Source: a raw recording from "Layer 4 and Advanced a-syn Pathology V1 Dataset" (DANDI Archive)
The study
Alpha-synuclein preformed fibrils, which seed Lewy-like aggregates, were injected into mouse primary visual cortex (V1). Neuronal calcium was imaged there in vivo, in layer 4 at 3-6 months and in another mouse line at a later stage.

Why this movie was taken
It is one of many runs, visually stimulated or spontaneous, collected to follow V1 activity after injection. Live Scnn1a-Cre:GCaMP8s mouse 1270, 4 months after injection; the file does not say whether it received fibrils or was a control. Two-photon imaging of GCaMP8s, mainly in layer 4 excitatory neurons; it brightens when they fire and does not label aggregates. The run is labelled DG, read as drifting gratings; stimulus times are not stored. Left: fluorescence, fixed contrast. Right: same field, dF/F above each pixel's 30th percentile in this clip, 0% black to +120% white; fine speckle is noise, embossed edges are tissue motion. Recorded at 10 Hz, 4 raw frames averaged per movie frame (about 0.4 s); 150 frames, 0-59.6 s, an excerpt (raw frames 467-1066 of 1500). Rigidly aligned and smoothed; bleaching not corrected. Scale not recorded; the picture may be rotated or mirrored.

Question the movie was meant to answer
Which labelled cells, if any, change in fluorescence during the run, when, and are any changes shared between cells?

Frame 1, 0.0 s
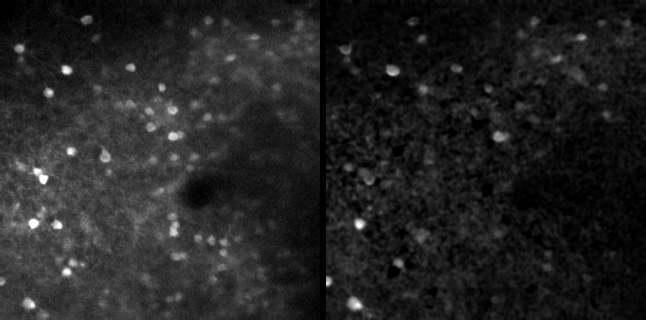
Excitatory neurons of primary visual cortex, mainly in layer 4, are being watched at work in a live mouse. Layer 4 is a main target of visual thalamic input, and its cells pass that drive on to other layers. When a neuron fires, voltage-gated channels admit calcium, which binds GCaMP8s and brightens the soma; the signal fades as calcium is cleared, so it reports recent spiking smoothed over a fraction of a second or more. In mouse V1, drifting gratings usually recruit sparse subsets of cells by orientation and direction. The wider study asks whether fibril-seeded alpha-synuclein pathology alters such activity, but this animal's treatment is unknown and aggregates are unlabelled.

The excerpt opens mid-run with the network already sparsely active. A few well-separated somata, including ones on the left and lower left, stand well above their own baselines, while most cells and the surrounding neuropil stay near theirs. Resting brightness is a poor guide to firing: several somata bright in raw fluorescence are dark in dF/F, so they are at or below baseline and probably just hold more indicator or resting calcium. The dark oval lacking labelled cells is probably a blood vessel. One frame cannot show whether the active cells share a trigger.

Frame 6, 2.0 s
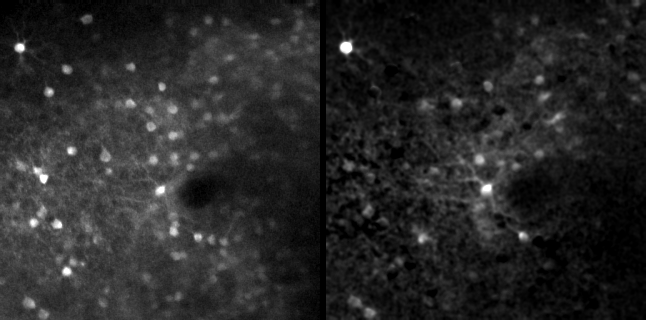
Activity passes from one small set of neurons to another. Several cells active at the start, including the lower-left ones, fade over the first second as their calcium clears. The neuron near the upper-left corner brightens by 0.4 s and stays bright through 2.0 s, which suggests repeated firing, though the display scale saturates. Over a second later, the neuron beside the presumed vessel goes from below baseline to strongly active, mostly between 1.6 and 2.0 s.

Both cells also show their dendrites, probably because back-propagating spikes open calcium channels there; local synaptic or dendritic events could contribute. The staggered onsets argue against one synchronous burst across the field. Still, a few cells around the vessel and above it rise more modestly at about 1.6-2.0 s, so part of this response may be shared. A common grating preference, local excitation or an arousal change could explain that; without stimulus times, the movie cannot separate them.

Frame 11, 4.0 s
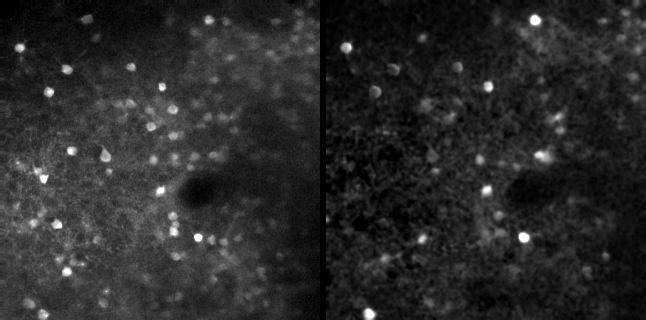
Activity keeps moving between small groups of neurons, now with some clearer overlap. By 2.4 s, as the vessel-side neuron's dendritic signal fades, two other cells bordering the presumed vessel, one above and one below, rise sharply and stay bright to 4.0 s. With GCaMP8s, such a plateau suggests continued spiking rather than the slow decay of one burst. A cell farther to the lower left peaks later, at about 2.8-3.2 s, then declines, while the upper-left neuron fades as calcium clears. The vessel-side soma dips at 2.8 s and partly recovers, perhaps with renewed firing.

By 3.6-4.0 s, a neuron near the top edge and another at the bottom become strongly active. These distant cells may share an input, such as a grating they both prefer, but coincidence is possible. Fainter, simultaneous brightening of several upper-left somata at 4.0 s is less secure, because the raw image also sharpens, suggesting a small focus shift.

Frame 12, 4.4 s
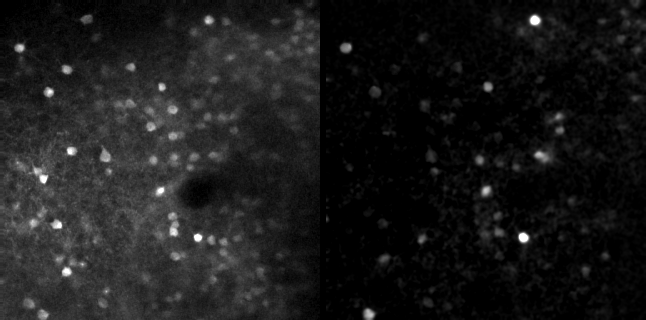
The shared field-wide signal drops while a few neurons stay strongly active. The neuron below the presumed vessel and the one near the top edge remain at or near the display limit, so both probably keep firing, or have fired recently enough that their calcium has yet to clear. The pair above the vessel, the vessel-side neuron and the bottom cell dim but stay well above baseline, consistent with slowing spikes and calcium clearance.

Neuropil across the whole field falls by about 14% within this 0.4 s step. Bright, quiet somata on the left lose only about 5%, so a drop in excitation light is not the cause, and the same structures stay in view, which does not suggest a focus shift. The likeliest reading is that many fine dendrites and axons fall quiet together. In mouse V1, layer 2/3 neuropil responds to drifting gratings more reliably than nearby somata and fluctuates coherently across the field (PMC5519560). The faint upper-left somata fade in the same step, so their brightening at 4.0 s is weak evidence of coordinated firing. The distant top and bottom neurons now diverge somewhat, so any input they share is not driving them equally.

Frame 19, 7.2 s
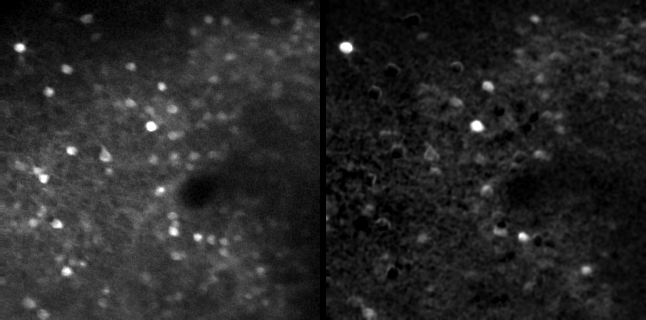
The active set turns over again as two well-separated neurons begin firing almost together. The upper-left neuron, active earlier and then fading, and a neuron above and to the left of the presumed vessel both start to rise at 5.2 s and reach the display limit by 5.6 s. Each also shows dendrites, probably from back-propagating spikes. The upper-left cell's dendritic signal has largely gone by 6.4 s while its soma stays bright, as expected if thin processes clear calcium faster after a strong burst. Both somata remain bright to 7.2 s, so some firing may continue. Their matched onset suggests shared input, though two cells could coincide by chance.

Meanwhile the top-edge neuron falls to less than half of its peak but stays clearly above baseline, while the one below the vessel declines more slowly and partly recovers after 6.4 s, perhaps with a few more spikes. A cell at the lower right becomes clearly active by 6.4 s and is brighter at 7.2 s.

Neuropil climbs back across the whole field between 6.4 and 7.2 s. Tissue motion leaves crescents around many somata at 7.2 s, so single faint cells are insecure there, but motion alone would not lift all parts of the field together, so shared activity in fine processes is likely.

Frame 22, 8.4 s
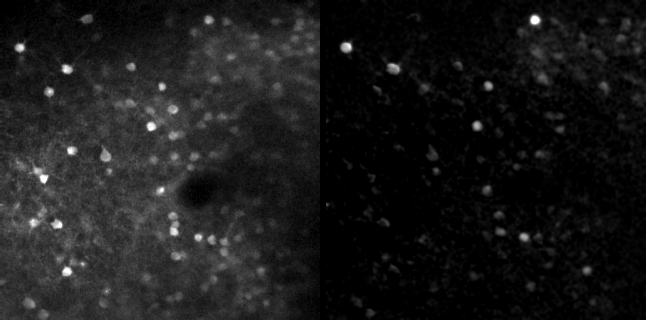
Two well-separated neurons, both away from the presumed vessel, begin firing strongly at nearly the same time. The top-edge neuron, still partly elevated from its earlier response, jumps at 8.0 s and reaches the display limit by 8.4 s, so this is probably a fresh burst. A cell just inward of the upper-left neuron goes from near baseline to bright over the same frames, its fine dendrites now visible, as expected if back-propagating spikes carry calcium into them. A sharper raw image at 8.0 s helps reveal these processes, but is unlikely to explain the large somatic rises.

The bottom cell that rose with the top-edge neuron near 4.0 s dims this time, which weakens the idea of a consistently shared drive. The upper-left neuron and the one above the vessel decline slowly, consistent with calcium clearance.

A diffuse patch near the top-edge neuron brightens by 7.6 s and partly persists while neuropil elsewhere drops, so it may be local dendritic or axonal activity. The field-wide drop at 8.4 s comes 4 s after the one at 4.4 s. It again exceeds the change in bright, quiet somata, so it probably reflects fine processes falling quiet together, perhaps in step with a repeating stimulus.

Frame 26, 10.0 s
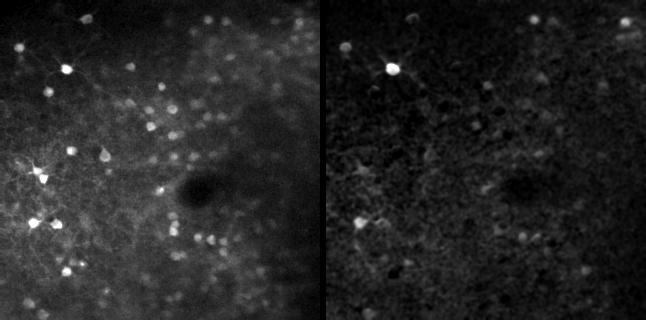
Activity shifts toward the left side of the field as a new group of neurons begins to fire. Until 9.2 s most active cells fade, consistent with calcium clearance, while neuropil stays low. At 9.6 s the neuron just inward of the upper-left cell brightens sharply with dendrites visible, reaching the display limit by 10.0 s, probably from a fresh burst. The top-edge neuron, which rose with it near 8.0 s, does not join in and stays well below its peak, so their shared onset does not mean a lasting shared drive.

A lower-left neuron also rises at 9.6 s and is brighter at 10.0 s, its dendrites standing out first. A cell near the upper-right corner follows a similar course, and a branched neuron above the lower-left cell brightens by 10.0 s with short dendrites. These onsets coincide with a rise of about 16% in neuropil across the field within one frame step. The tissue hardly moves sideways in that step and most of the field brightens together, so a shared input reaching many fine processes is plausible, with only some somata driven hard enough to fire strongly.

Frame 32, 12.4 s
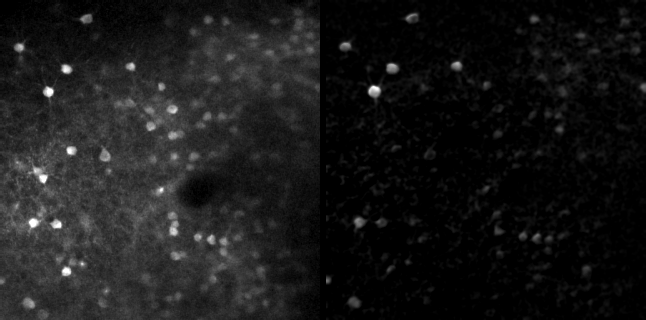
Activity in the left-hand group subsides, then neighbouring upper-left neurons take over. From 10.0 to about 11.2 s, the cell just inward of the upper-left neuron loses its dendritic signal and its soma fades, as does the lower-left neuron, consistent with calcium clearance after a burst. The branched neuron's rise lasts less than a second, soma and dendrites together, which fits a brief burst.

A cell near the top edge above this group climbs from 11.2 s. At 12.0 s it peaks, while the inward cell rebounds and a cell to the right steps up in the same frame, so these three neighbours share part of their timing. A fourth, just below, stays near baseline until 12.0 s, then becomes strongly active by 12.4 s with dendrites visible, probably from a sharp burst. This last rise comes as neuropil falls by about 12%, so a general brightness increase cannot explain it. The drop comes 4 s after the one at 8.4 s, as that one followed 4.4 s, which fits a regular drive to the cortex. Shared or local excitatory input could explain the joint step at 12.0 s, but the later cell shows that the group does not fire as one unit.

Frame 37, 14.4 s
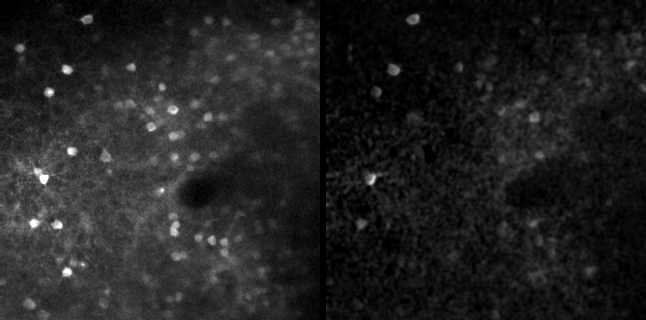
The upper-left burst ends, and activity partly shifts to a left-hand neuron and to cells and neuropil above the presumed vessel. Most of the recently active upper-left somata drop by 12.8 s. Neuropil barely changes in that step, so calcium clearance after the spikes stop is enough to explain it. The neuron that burst at 12.4 s partly rebounds at 13.6 s, perhaps with a few more spikes, then fades. The upper-left corner neuron returns to baseline, while the group's top-edge and inward cells stay elevated, so their firing or calcium clearance differs.

The left-hand neuron builds gradually from 13.6 s and is clearly active with a dendrite visible by 14.4 s; its earlier crescent outline suggests some motion. A soma above and to the right of the vessel rises at 14.0-14.4 s as surrounding neuropil brightens. Neuropil is also recovering across much of the field, but the patch above the vessel stands out from it, so local input there is plausible on top of the shared rise.

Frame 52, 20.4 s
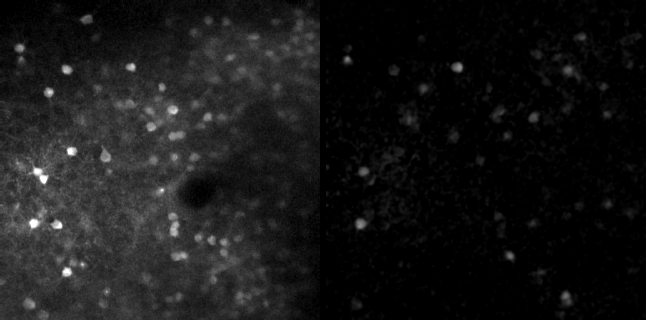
Activity spreads across separate groups, then one left-hand neuron fires strongly. Between 15.2 and 16.0 s, three upper-left neurons and the lower-left neuron brighten, as do two cells below the presumed vessel. The lower-left cell's long dendrites also fill with calcium, probably through back-propagating spikes. At 16.4 s another cell below the vessel and one at the lower right step up together. Shared drive is plausible because these distant somata rise while neuropil stays fairly flat, though the two sets start about 0.4 s apart.

By 17.6 s, the upper-left group is fading, but the neuron touching the earlier left-hand cell lights up with dendrites radiating on all sides. Its dendritic signal is largely gone by 18.4 s, and soma and dendrites brighten again at 18.8 s, probably from renewed firing, although motion edges blur that frame.

Neuropil falls away over about 1.5 s to 20.4 s, and faint somata stand out once it dims; the somata change less than the neuropil, so this is quieter neuropil rather than silenced cells. The rightmost neuron of the upper-left group has brightened again by 19.6 s and holds, so it has probably fired again. The lower-left cell remains elevated, consistent with prolonged firing.

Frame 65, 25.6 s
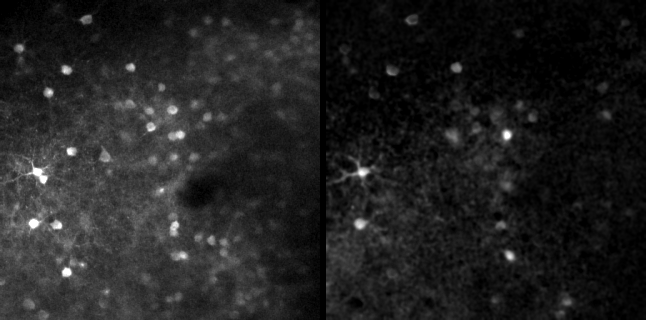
Sustained firing in a few neurons now overlaps with fresh bursts in others. The lower-left cell dips at 22.0 s, then rebounds by 22.8 s with a dendrite visible soon after, so its long elevation probably reflects repeated bursts rather than one slow decay. The below-vessel neuron that stepped up at 16.4 s builds again more gradually, reaches a plateau around 24.0 s and stays bright, suggesting continued spiking. Meanwhile the lower-right cell fades, consistent with calcium clearance.

A neuron above the vessel rises at 24.0 s and is near the display limit by 24.8 s. The left-hand cell that burst near 17.6 s begins to brighten at 24.8 s and shows strong soma and dendrites by 25.2 s, as expected from a new burst with back-propagating spikes. Its later rise argues against one synchronous trigger, though a sustained shared input remains possible.

Fainter brightening around the above-vessel neuron may be local activity. Neuropil also rises widely at 25.2 s, as the left-hand burst peaks in its dendrites, so a shared input to many fine processes may accompany these bursts.

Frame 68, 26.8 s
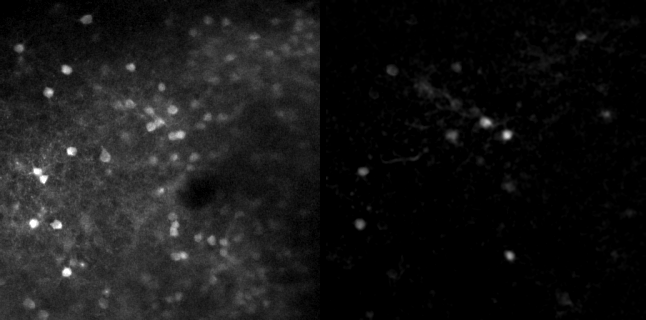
The left-hand neuron's burst ends as a neighbour of the active above-vessel neuron brightens. The left-hand cell's dendritic signal shrinks by 26.0 s, when its soma is only just reaching its peak, and is nearly gone by 26.4 s while the soma fades more slowly through 26.8 s. This repeats the order seen after its burst near 17.6 s and fits faster calcium clearance in thin processes. The cell just inward of the upper-left corner neuron brightens briefly at 26.0-26.4 s, then falls.

A strip of fine processes reaching from the upper-left group toward the vessel starts to brighten at 26.4 s. The new soma at its end, faint until then, is strongly active at 26.8 s. The strip could be that cell's dendrites or local input fibres. A separate thin process near the left-hand cells also lights up without an obvious parent soma, so its cell may lie outside the focal plane.

Neuropil drops by about 9% at 26.8 s. Quieter surroundings make these fine structures easier to see, but the end soma doubles its signal in that same step, so its response is real.

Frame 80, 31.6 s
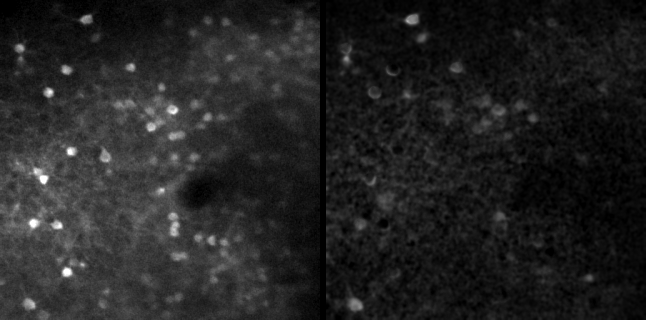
Activity passes from the cells above the vessel to the upper-left group, where two neurons fire in turn. The above-vessel pair and the cell below the vessel fade between 26.8 and 30.0 s, consistent with calcium clearance. Meanwhile a soma appears by 27.6 s at the far end of the bright strip of processes and stays bright to 29.2 s. The strip could therefore be this cell's dendrites, or fibres linking an active pair, rather than belonging only to the neuron at its vessel end. Near the upper-right corner, a soma and the surrounding neuropil brighten together at 27.6 s, so that patch may share local input.

By 30.8 s the top-edge neuron of the upper-left group is strongly active with radiating dendrites, probably filled by back-propagating spikes. At 31.6 s its soma remains bright but the dendrites have largely faded, as after earlier bursts.

The lower-left corner neuron also rises clearly at 31.6 s, but neuropil increases widely and crescents mark motion, so the fainter rises above the vessel are insecure.

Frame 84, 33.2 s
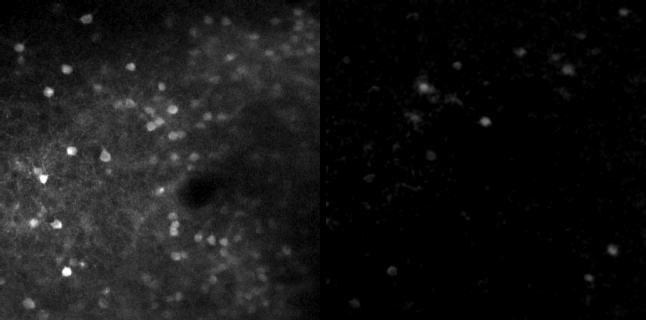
The strip of processes between the upper-left group and the cells above the vessel lights up again, with a soma at each end. The far-end soma is already faintly visible at 31.6 s. The strip and the vessel-side end follow at 32.0 s, and all are brighter at 32.4 s. By 33.2 s the strip has mostly faded while both somata stay bright, the usual order after a burst. This recurrence suggests an active pair, connected or sharing input. The strip appears at 32.0 s while neuropil is still near its high point, and neuropil falls only afterwards, so a dimmer background does not explain its return. The thin process near the left-hand cells reappears too, still without a visible soma.

A lower-right neuron strengthens gradually from 32.0 s, before the largest neuropil drop. In the upper right, a diffuse rise at 32.0 s gives way to several distinct somata by 32.8 s, perhaps a locally shared response. The top-edge and lower-left corner neurons fade, consistent with calcium clearance.

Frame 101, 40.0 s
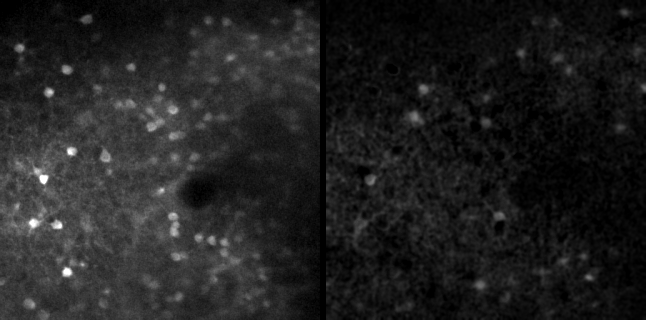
The neurons at the two ends of the recurring strip now separate. The vessel-side soma stays bright to 34.4 s, then fades, while the upper-left one climbs to the display limit at 36.0 s, dips, and peaks again around 37.6 s. It stays bright through 36.4-36.8 s, when neuropil falls to its lowest level so far, so general brightening cannot explain its signal. Repeated firing is likely, and any drive the pair shares is brief or unequal.

By 38.8 s, this upper-left cell has dimmed and the neuron just below it is strongly active, another handover between neighbours. Of the touching left-hand pair, the cell that was active near 14.4 s fires, with dendrites visible at 38.8 s and mostly lost by 40.0 s while its soma stays bright. Its partner, which burst near 17.6 and 25.2 s, stays dark, so touching cells can be driven quite separately. The lower-left corner neuron, active in two bouts between 35.2 and 37.6 s, fades. Several lower-right somata and nearby neuropil brighten together at 38.8 s, perhaps through shared local input, then weaken.

A bottom neuron rises by 39.2 s and stays up to 40.0 s. The bright soma below the vessel is less secure, because the dark area beside it and the softer image suggest motion.

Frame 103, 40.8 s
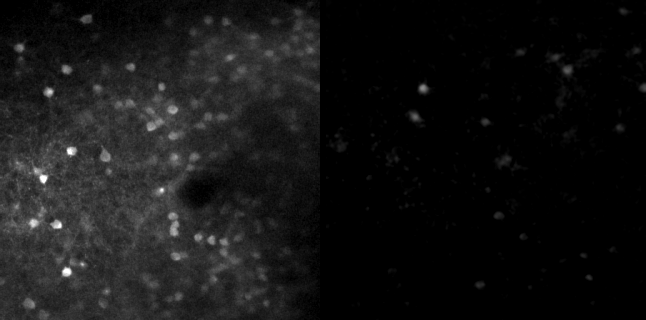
The upper of the two neighbouring upper-left neurons fires again while most other activity subsides. Its soma, the one that peaked around 36.0 and 37.6 s, rises clearly at 40.4 s and has dimmed by 40.8 s, while the cell just below it stays elevated but fades. The handover between them was therefore not final, and renewed spiking in the upper cell is likely because it brightens as the background falls.

The left-hand neuron's remaining somatic signal nearly vanishes by 40.8 s, and the bottom neuron also fades, as expected from calcium clearance. Neuropil collapses across the field by about 11% at 40.8 s, far more than several bright, quiet somata on the left, so shared activity in fine processes has probably stopped. It comes about 4 s after the deep fall at 36.4-36.8 s, close to the spacing seen early in the run.

An upper-right soma and small patches of processes around it stand out against this drop, as does a diffuse patch above the vessel, probably from local activity. The soma below the vessel also remains slightly above baseline in the sharper image, which makes some real activity there more plausible.

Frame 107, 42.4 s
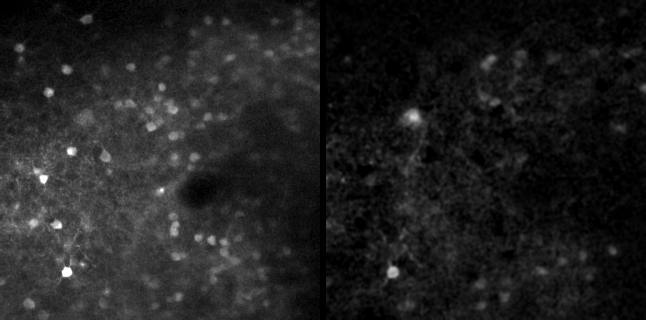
A lower-left neuron that has been mostly quiet fires a burst, and a second neuron follows in the upper-left group. The lower-left cell lies below the one whose long dendrites lit up near 16 s, and that earlier cell stays dark. Its soma first appears as a faint ring at 41.2 s, as expected if calcium rises in cytoplasm around a nucleus that largely excludes GCaMP8s. Its dendrites stand out in several directions by 41.6 s, probably through back-propagating spikes. They then fade while the soma keeps brightening to 42.4 s, so firing probably continues. Separate branch segments just above it stay visible without clearly joining its soma, so they may belong to another cell.

The lower of the two upper-left neighbours rebounds from 42.0 s with a descending process visible, while the upper one fades. Nothing here shows whether the two active cells are connected.

Neuropil recovers across the field from 41.6 s, about 19% between 40.8 and 42.4 s, with little tissue movement. A shared input to many fine processes probably returns as these cells fire, and a few somata above the vessel rise with it.

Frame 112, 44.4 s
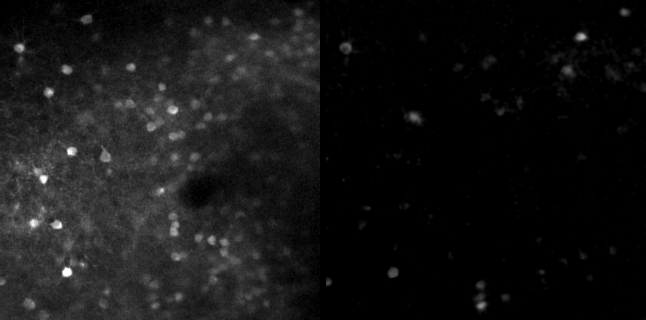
Activity moves to the edges of the field, with separate groups recruited within about two seconds. A bottom cluster of neighbouring neurons, faintly up since 41.6 s, brightens clearly at 42.8 s, and its lowest soma is strongest by 43.6 s. In that same frame the upper-left corner neuron shows radiating dendrites, and a cell in the upper-right corner rises. A second upper-right soma joins by 44.0 s as nearby neuropil brightens, perhaps through shared local input. These staggered onsets fit overlapping drive better than one synchronous burst. The corner neuron's soma then becomes a clearer ring, consistent with cytoplasmic calcium around an indicator-poor nucleus.

The earlier active lower-left and upper-left somata fade slowly, consistent with calcium clearance. The branch segments just above the lower-left cell meet at a dim body at 42.8-43.2 s, so they probably belong to this second, slightly defocused neuron.

At 44.4 s neuropil falls by about 15%, close to 4 s after the previous drop. Several bright, quiet somata lose only 2-5%, so the fall probably lies in the fine processes themselves. The edge somata and upper-right patches persist through it, supporting real activity there.

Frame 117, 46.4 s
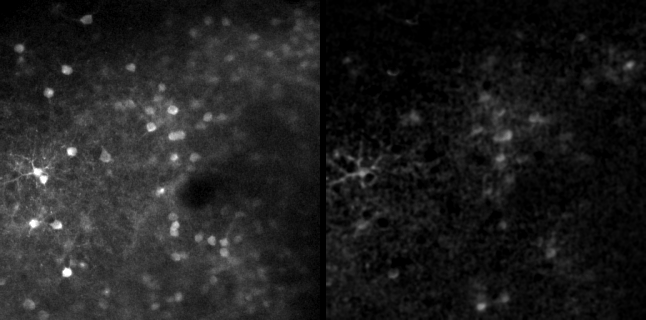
The active set moves from the field's edges to a left-hand neuron and a cluster above the presumed vessel. The edge cells fade at different rates: the upper-left corner neuron is nearly at baseline by 45.2 s, while one upper-right soma declines more slowly as another below it brightens. Above the vessel, diffuse neuropil rises first at 45.2 s, one soma stands out at 45.6 s, and neighbours, including a touching pair, follow by 46.0-46.4 s. That order fits local input recruiting nearby cells in turn, before the broad neuropil rise.

The left-hand neuron that burst near 17.6 and 25.2 s becomes active again while the cell touching it stays dark. Its dendrites stand out at 45.2 s, but its soma starts to brighten in the same frame from below its usual level and becomes distinct in dF/F only by 46.4 s. Dendrites and soma therefore rise together, as expected from back-propagating spikes, and nothing shows dendritic input leading.

Neuropil rises across the field at 46.0-46.4 s, about 4 s after its previous recovery. Crescents mark some motion, so the fainter lower-left processes remain less secure.

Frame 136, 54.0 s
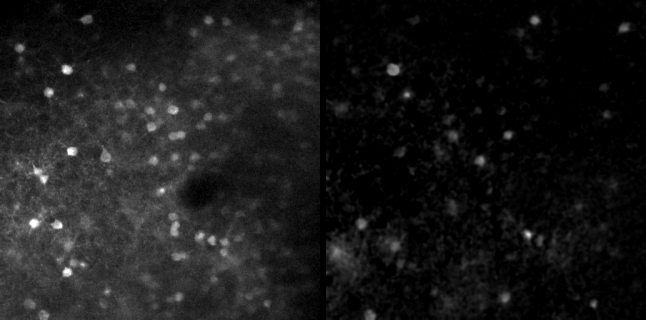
Activity passes through several small groups, with overlapping but unmatched time courses. At 47.6 s the upper-left corner neuron and a cell to the right of the left-hand pair both show dendrites around ring-like somata, probably from fresh bursts. The corner cell reaches the display limit at 48.0 s, dips, recovers at 50.0-50.4 s and fades; the other dims and partly recovers near 49.2 s. One soma above the vessel stays bright from 47.6 to 50.4 s, while another, just left of the vessel, rises from 48.0 s and peaks near 51.2 s, so local recruitment is staggered.

Below the vessel, one neuron fires briefly and strongly, rising from 51.2 s to the display limit at 52.0 s. Two upper-right cells rise about then, just before neuropil falls at 52.4 s.

The dim body above the lower-left neuron that fired near 42 s shows radiating dendrites at 48.8-49.2 s and again at 51.6 s, while that neuron stays near or below baseline, so these branches are its own. A diffuse patch beside it persists from 50.4 s through the low neuropil at 52.8 s, suggesting local or out-of-plane activity. By 54.0 s the cell just inward of the upper-left corner neuron has fired again.

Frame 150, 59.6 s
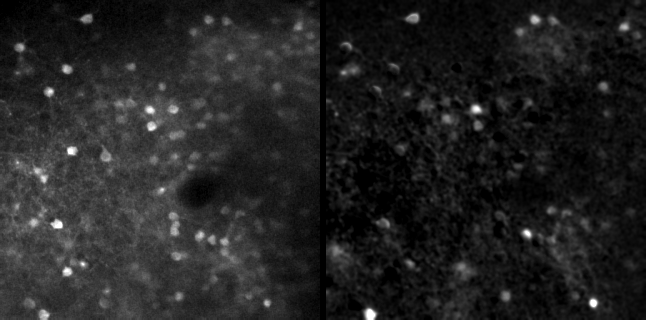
Cells above the presumed vessel fire in turn, while distant neurons are recruited separately. One soma there rises at 55.6-56.0 s. A neighbour joins by 56.8 s with a process visible, probably from back-propagating spikes, and stays bright to 58.8 s. A third, just above it, climbs from 58.0 s and nears the display limit at 59.6 s as the second dims. Local excitation or overlapping inputs with different tuning could produce this order.

Two upper-right cells jump together at 54.4 s, but one fades sooner. The bottom cell that fired near 4 s returns abruptly at 57.6 s and stays at the display limit; the top-edge neuron that rose with it then joins only at 59.6 s, so their timing is not fixed. The neuron below the vessel rises from 57.6 s and holds a plateau from 58.0 s, and a lower-right corner cell flares at 59.2 s. The final neuropil rise comes where the 4 s rhythm would place it, though crescents show motion too.

Across the excerpt, many neurons change in small, shifting groups with partial overlap. No clear field-wide burst of somatic firing appears, and nothing here shows an effect of alpha-synuclein.

